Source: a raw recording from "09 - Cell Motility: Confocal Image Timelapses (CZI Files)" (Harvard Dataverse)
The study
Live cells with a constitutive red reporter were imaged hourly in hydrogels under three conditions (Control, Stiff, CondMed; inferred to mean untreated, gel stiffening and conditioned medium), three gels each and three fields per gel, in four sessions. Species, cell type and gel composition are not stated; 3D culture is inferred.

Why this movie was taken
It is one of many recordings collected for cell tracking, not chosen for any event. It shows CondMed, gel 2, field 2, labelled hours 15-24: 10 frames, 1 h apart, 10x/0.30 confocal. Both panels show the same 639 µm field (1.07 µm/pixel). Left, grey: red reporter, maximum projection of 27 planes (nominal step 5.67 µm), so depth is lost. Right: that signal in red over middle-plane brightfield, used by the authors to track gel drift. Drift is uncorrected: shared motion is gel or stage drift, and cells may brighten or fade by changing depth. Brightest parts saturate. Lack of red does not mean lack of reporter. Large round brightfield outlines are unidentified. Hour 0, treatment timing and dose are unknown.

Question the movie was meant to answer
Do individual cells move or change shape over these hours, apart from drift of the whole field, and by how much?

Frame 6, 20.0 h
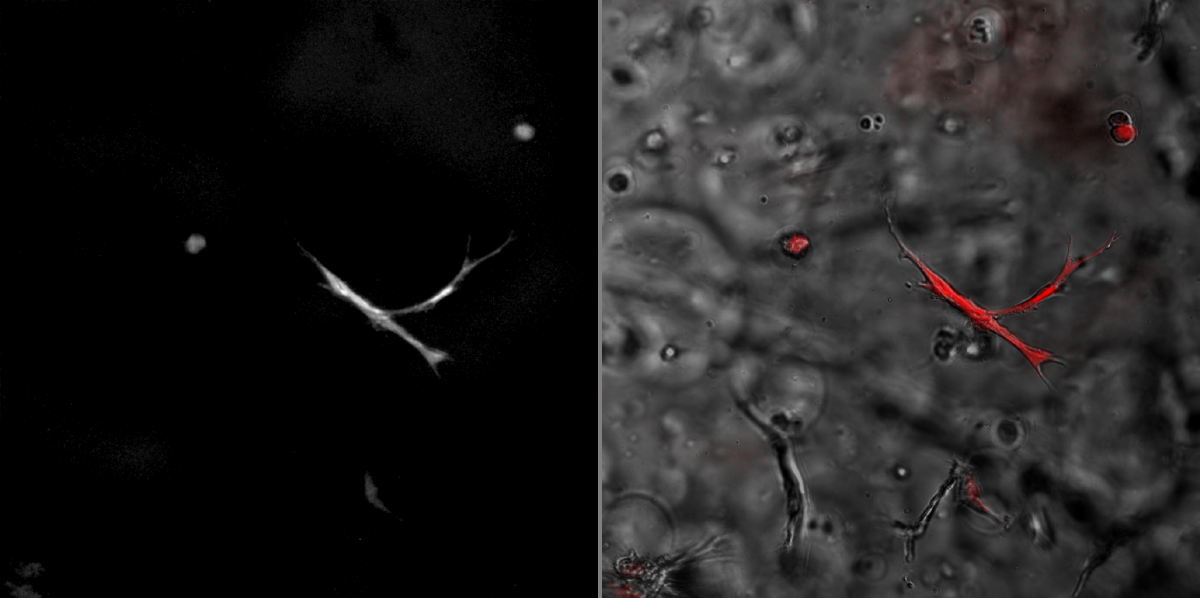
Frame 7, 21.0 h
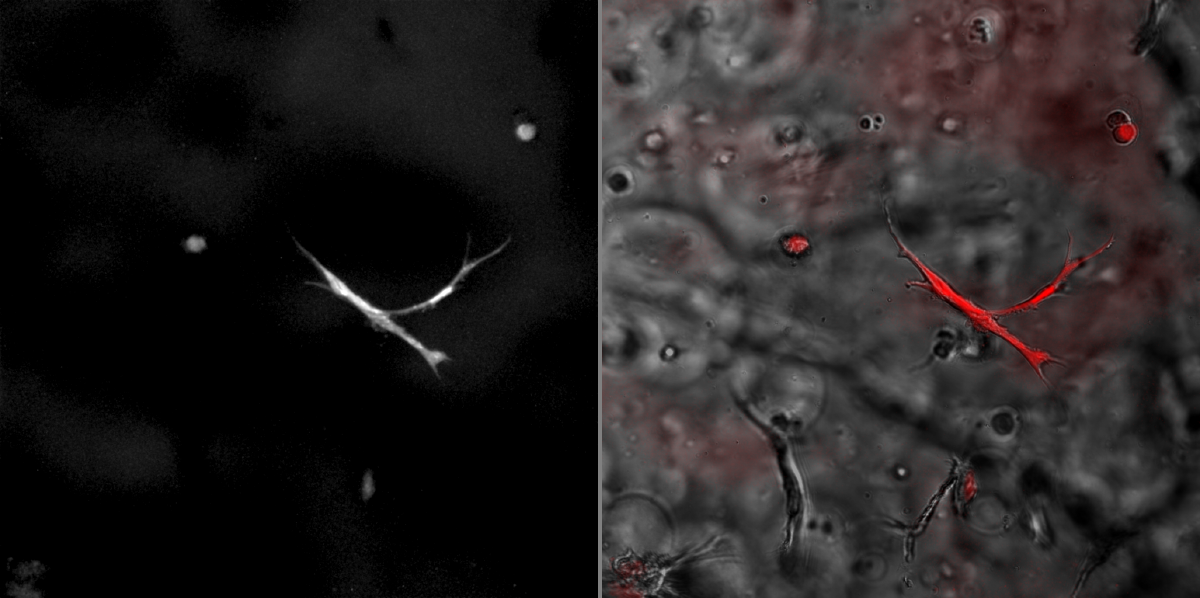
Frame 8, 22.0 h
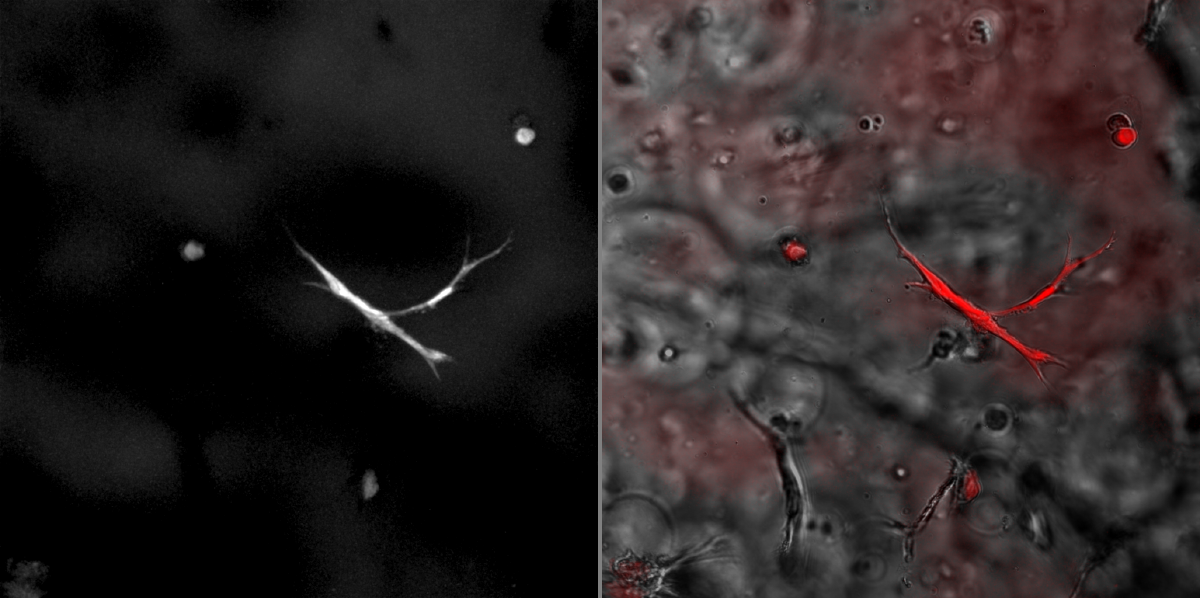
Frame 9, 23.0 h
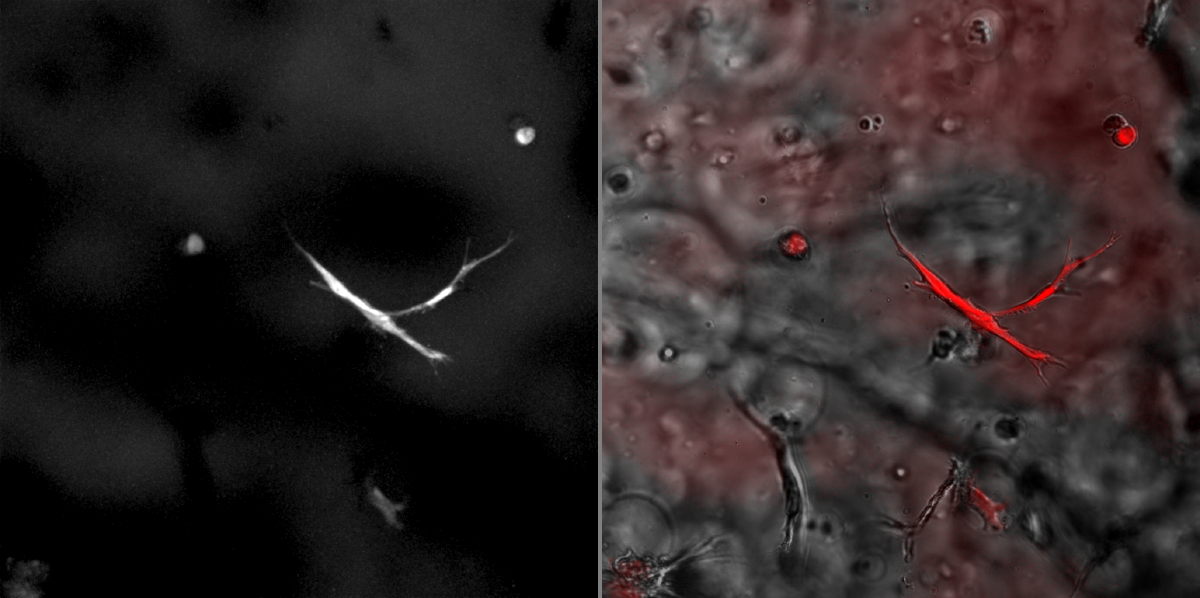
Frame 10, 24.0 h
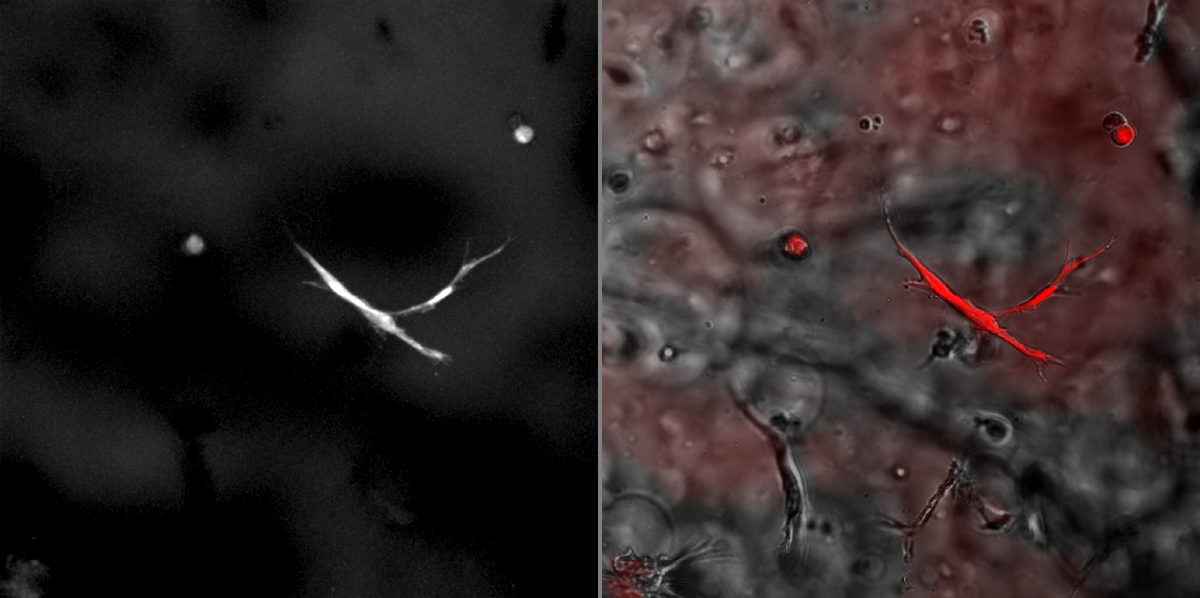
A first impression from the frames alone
Abrupt reporter loss just after translocation, with a sharp cell-like body still in place. Seen: at 23 h the cell is a clearly labelled forked spindle. At 24 h only faint reporter remains, while a sharp compact crescent with a thin tail lies at its leading end and the other labelled cells stay bright. Inference: cytosolic reporter may have leaked through a failed membrane, perhaps ending the migration attempt. The crescent could instead be a different unlabelled cell, with the labelled one thinned or out of the sampled depth. Loss within an hour is faster than ordinary turnover of a stable fluorescent protein would give.

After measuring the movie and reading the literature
Sudden fading of one cell: cause unresolved
One small glowing cell lost most of its signal within an hour while a sharp crescent appeared in the same place, but a similar cell in a sister gel faded less deeply and recovered twice, so a move in depth is somewhat likelier than a burst membrane, and neither could be tested here.

The tests that would decide the cause could not be run: the separate planes, later frames and a viability dye are all missing. What follows separates what is seen from what is inferred, for one cell and one event.

Seen: a small labelled cell stretches along a round outline at 23 h as an evenly red, forked spindle. At 24 h its integrated red has fallen from 64.9 to 6.5, while four reference objects change by -9% to +7%, two of them partly saturated. It is the only drop below 0.4 among 41 object-steps in the movie. A thin, faint band remains, and a sharp, tailed crescent lies on the outline's wall.

Leakage through a failed membrane would fit the speed. Macrophages expressing cytosolic tdTomato or GFP lose it rapidly, starting minutes after permeabilisation, while they swell and stop moving (PMC5682879). This crescent is tapered rather than swollen, but one frame is weak evidence.

A sister gel offers one comparison. In CondMed Gel3 Image1, one labelled cell inside a round outline dimmed and recovered twice: fixed-box red 22.9, 7.7, 27.7, then 28.6, 8.2, 18.2, 37.9. In its dim frames it looks sharp and bright-edged with faint red, much like the crescent. Leaked reporter should not return within hours, so a similar appearance can arise without it, provided this is one cell throughout. The comparison is imperfect: these dips were about 3- to 4-fold, shallower than the loss here, and that cell overlapped faintly red debris. In both cells red falls as brightfield contrast rises (r = -0.88 and -0.76, 10 frames each), which fits movement relative to focus without proving it.

Sharp processes with no displayed red lay on the same outline at 16, 18 and 19 h. They suggest an unlabelled neighbour or uncollected red, but the display floor clips 86-98% of pixels in those frames, so faint reporter could be hidden.

My ranking is depth or geometry about 52%, an unlabelled neighbour about 23%, leakage about 18%. Against depth, the nominal stack spans about 150 µm around the brightfield plane and the remnant is narrower, not blurred. Against relying on that, labelled cells elsewhere fade while sharp in brightfield, and the record warns about imaged depth.

The maximum projection could itself have produced the loss: it discards depth, misses anything outside the planes, and its display floor hides weak signal. I class it as a probable projection effect, as an inference. The record does not mention the event, and searches found no accompanying paper. The practical lesson is modest: in these movies, loss of red alone should not be scored as death.

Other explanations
1. The crescent is an unlabelled or weakly labelled neighbour and the labelled cell thinned or moved: about 23%. For: 3 of 3 processes with no displayed red on the same path at 16, 18 and 19 h; cluster wider than the red patch. Against: display clipping could hide weak red; the 20 h process was partly red; the labelled cell must still fade within an hour.
2. Membrane failure with leakage of soluble reporter: about 18%. For: roughly 10-fold loss with steady neighbours, faint remnant, dark core lacking red, deeper than the reversible dips; rapid reporter loss on lysis is published. Against: reversible look-alike in 1 sister-gel cell; crescent tapered and tailed, with no swelling or blebbing seen. Solubility of this reporter is not recorded.
3. Bleaching, laser change, whole-field drift, display fault or other: about 7%. Against: reference objects, drift of at most 0.15 px, and zero panel offset.

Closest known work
PMC5682879 (opened, passages) is the nearest: macrophages with cytosolic tdTomato or GFP lose fluorescence rapidly from 4-5 min after membrane permeabilisation, with movement stopping and swelling. Same: abrupt single-cell reporter loss. Differs: known trigger and viability dye there; here neither, and no swelling seen. Left as new, if leakage were true: only its timing after a move across a round outline in a gel, in one cell.
PMC6294780 (opened, passages): pyroptotic cells swell, then release cytosolic proteins. Differs: trigger, cell type, dye readout.
PMC9842866 (opened, passages): review of cell migration in hydrogels; the passages read describe confocal stacks, not this event.

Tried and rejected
- Whole-field drift, laser change and panel misregistration: disfavoured.
- Session-wide dimming: lowest around 18-20 h in most movies, but brightness was near its highest at 24 h.
- Simple defocus blur: not favoured; remnant is narrower.
- Zero red in the 16, 18 and 19 h processes as proof of an unlabelled cell: withdrawn as proof because of display clipping.
- The tracker merged the motile cell of CondMed Gel3 Image1 with a neighbour; it was remeasured by hand and by fixed box, which made its dips shallower.
- Big drops in CondMed Gel1 Image1 and Stiff Gel1 Image3: not counted as repeats, as other objects there fade too.
- Not testable: per-plane intensity, later frames, viability.

